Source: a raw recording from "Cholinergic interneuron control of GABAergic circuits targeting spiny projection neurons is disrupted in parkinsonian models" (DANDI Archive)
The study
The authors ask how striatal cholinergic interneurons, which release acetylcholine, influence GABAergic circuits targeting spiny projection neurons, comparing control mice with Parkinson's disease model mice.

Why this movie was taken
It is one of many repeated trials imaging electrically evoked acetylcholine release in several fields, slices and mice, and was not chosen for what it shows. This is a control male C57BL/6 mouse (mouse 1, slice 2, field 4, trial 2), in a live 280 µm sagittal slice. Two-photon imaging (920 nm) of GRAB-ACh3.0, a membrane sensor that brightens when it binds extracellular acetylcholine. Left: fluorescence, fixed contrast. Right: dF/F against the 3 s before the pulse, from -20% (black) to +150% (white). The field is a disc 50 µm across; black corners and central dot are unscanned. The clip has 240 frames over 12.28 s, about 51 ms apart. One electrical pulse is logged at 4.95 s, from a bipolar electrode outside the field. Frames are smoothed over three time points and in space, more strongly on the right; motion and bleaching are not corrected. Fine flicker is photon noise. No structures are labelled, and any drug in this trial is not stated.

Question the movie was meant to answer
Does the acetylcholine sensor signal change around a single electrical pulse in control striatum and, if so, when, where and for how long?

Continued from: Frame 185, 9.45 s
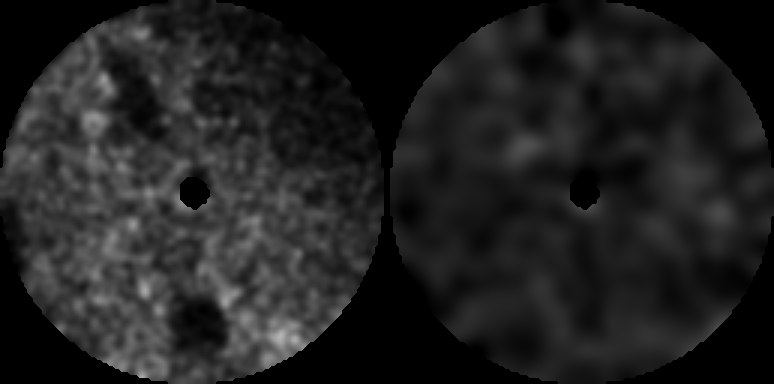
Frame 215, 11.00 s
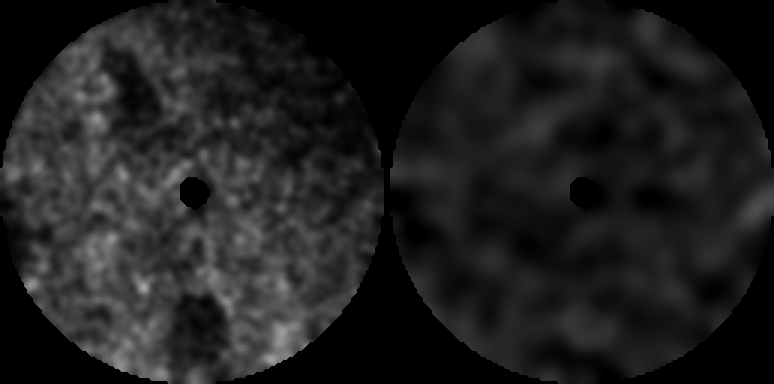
The system did not visibly change: acetylcholine stays near its resting level through about 6 s after the pulse, and the cholinergic axons show no further synchronized release. The neuropil average has slipped to about 3-4% below its pre-pulse level, in line with the slow bleaching seen throughout, rather than a new fall in acetylcholine. Light and dark patches come and go between moments about 250 ms apart, including a brighter one at the outer edge of the patch. That dim rim fluctuates repeatedly, so photon noise explains it better than local release.

The longer quiet period strengthens the reading of one broad response followed by full recovery. In other work, released acetylcholine acts on muscarinic autoreceptors to restrain further release, and dopamine can slow the interneurons through D2 receptors [PMC6587740]. If either acted here, it left no lasting dip in ambient acetylcholine large enough to see in one trial, though a small or brief one could be hidden.

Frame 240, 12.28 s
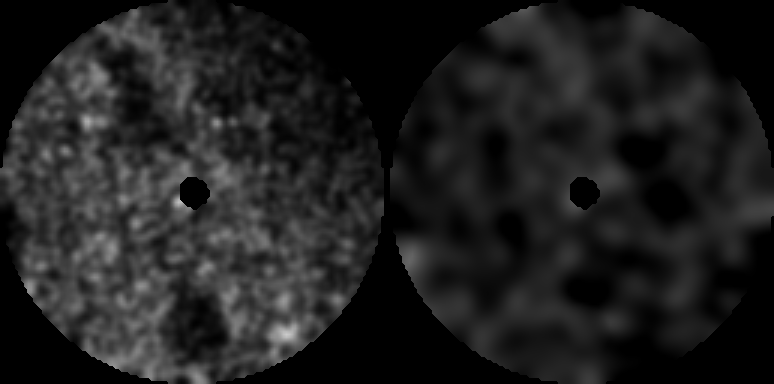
Acetylcholine stays near its resting level to the end of the recording, about 7.3 s after the pulse, and the cholinergic axons show no further synchronized release. The neuropil average lies about 3-4% below its pre-pulse dF/F, consistent with slow bleaching. The stronger light and dark patches in the current frame do not form a shared rise or dip. The raw mesh is grainier too, probably because the last frame has fewer neighbours to average. The dim outer edge brightens weakly again, as it has at several unrelated moments, so edge noise remains likelier than a release site.

In this trial, one pulse evoked a broad sensor rise within about 100 ms, strongest in sensor-rich neuropil, and recovery took about 2 s. Many release sites probably fired together. The signal halved in about 0.5 s, two to three times slower than in other control mice of this study, so acetylcholine itself probably lingered or kept being released here; the cause is not shown. Local differences need repeat trials, and the receptors or GABAergic circuits affected were not measured.

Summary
Cholinergic interneuron axons release acetylcholine into striatal neuropil, acetylcholinesterase breaks it down, and membrane GRAB-ACh3.0 reports the transmitter outside cells. Before the pulse the sensor showed no release event, only reshuffling, noise-like patches and a slow dimming (about 7% in the first 2 s, then roughly 0.5% per second) that other trials share and that is probably bleaching. Steady spontaneous release would be hidden in the baseline.

Around the pulse logged at 4.95 s, sensor-rich neuropil brightened together: very roughly 30-50% dF/F centrally at 4.93 s (a frame that smoothing and scan time can fill with later signal), then 60-85% in much of it by 5.04 s. Many release sites probably fired nearly together. The signal had begun to fall by 5.14 s, reached about 40-45% at 5.34 s, 10% at 6.32 s and 3-5% at 6.73 s, and was near rest by 7.91 s. In other mice of the study the same sensor recovers two to three times faster, so this tail probably includes lingering or continued acetylcholine as well as sensor unbinding. No second patch-wide rise followed, and the late 3-4% shortfall fits bleaching.

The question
Yes: the sensor signal rises clearly around one pulse. Onset falls at 4.93-4.98 s, the peak near 5.04 s; half the rise is lost by about 5.5 s, nine tenths by about 6.6 s, and recovery takes about 2 s. The rise spans nearly all sensor-rich neuropil and is weak over both gaps and much of the sensor-poor side, where low sensor prevents a conclusion about acetylcholine. The apparent start in the middle follows scan order, as in other trials.

The movie answers whether and roughly when clearly, but where and how long only partly. Smoothing blurs onset, the field is 50 µm wide, and sensor kinetics add to the decay. Key frames are 4.88-5.50, 6.32, 6.73 and 7.91 s. One trial cannot establish reliability or compare control with Parkinson's model mice.

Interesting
1. A sensor-rich patch beside the round gap reached only about 35-40% dF/F, half its surroundings, and stayed weak from 4.98 to about 6.1 s. A second spot 2-3 µm wide, near the sensor-poor side, also lagged from the peak to about 5.9 s. They may have fewer nearby release sites or more intracellular sensor. Confidence is moderate to high for the differences, since baselines were normal and the tissue did not move, but low for the cause. Repeat trials, saturating acetylcholine and labelled cholinergic axons would test this.

2. The whole response decayed slowly: half in about 0.5 s, against 0.15-0.26 s in four other mice (two control, two Parkinson's model). A field in another slice of this mouse was also slow to finish. Slow clearance, continued unsynchronized release or an unstated drug could do this; inhibiting acetylcholinesterase lengthens this sensor's signal in striatal slices [PMC13449880]. The mesh beside the round gap recovered last, by about 7.1-7.4 s. Confidence is high for the slow decay, low for the cause. Trials with and without an acetylcholinesterase inhibitor would help.

3. No broad dip below baseline, beyond slow bleaching, followed recovery. Any shared pause in interneuron firing may have been brief or masked by the slow decay, or tonic acetylcholine may have been low. Confidence is moderate for no large late dip, low for the cause. Simultaneous interneuron recordings, and a muscarinic antagonist to reveal tonic sensor signal, would test this.

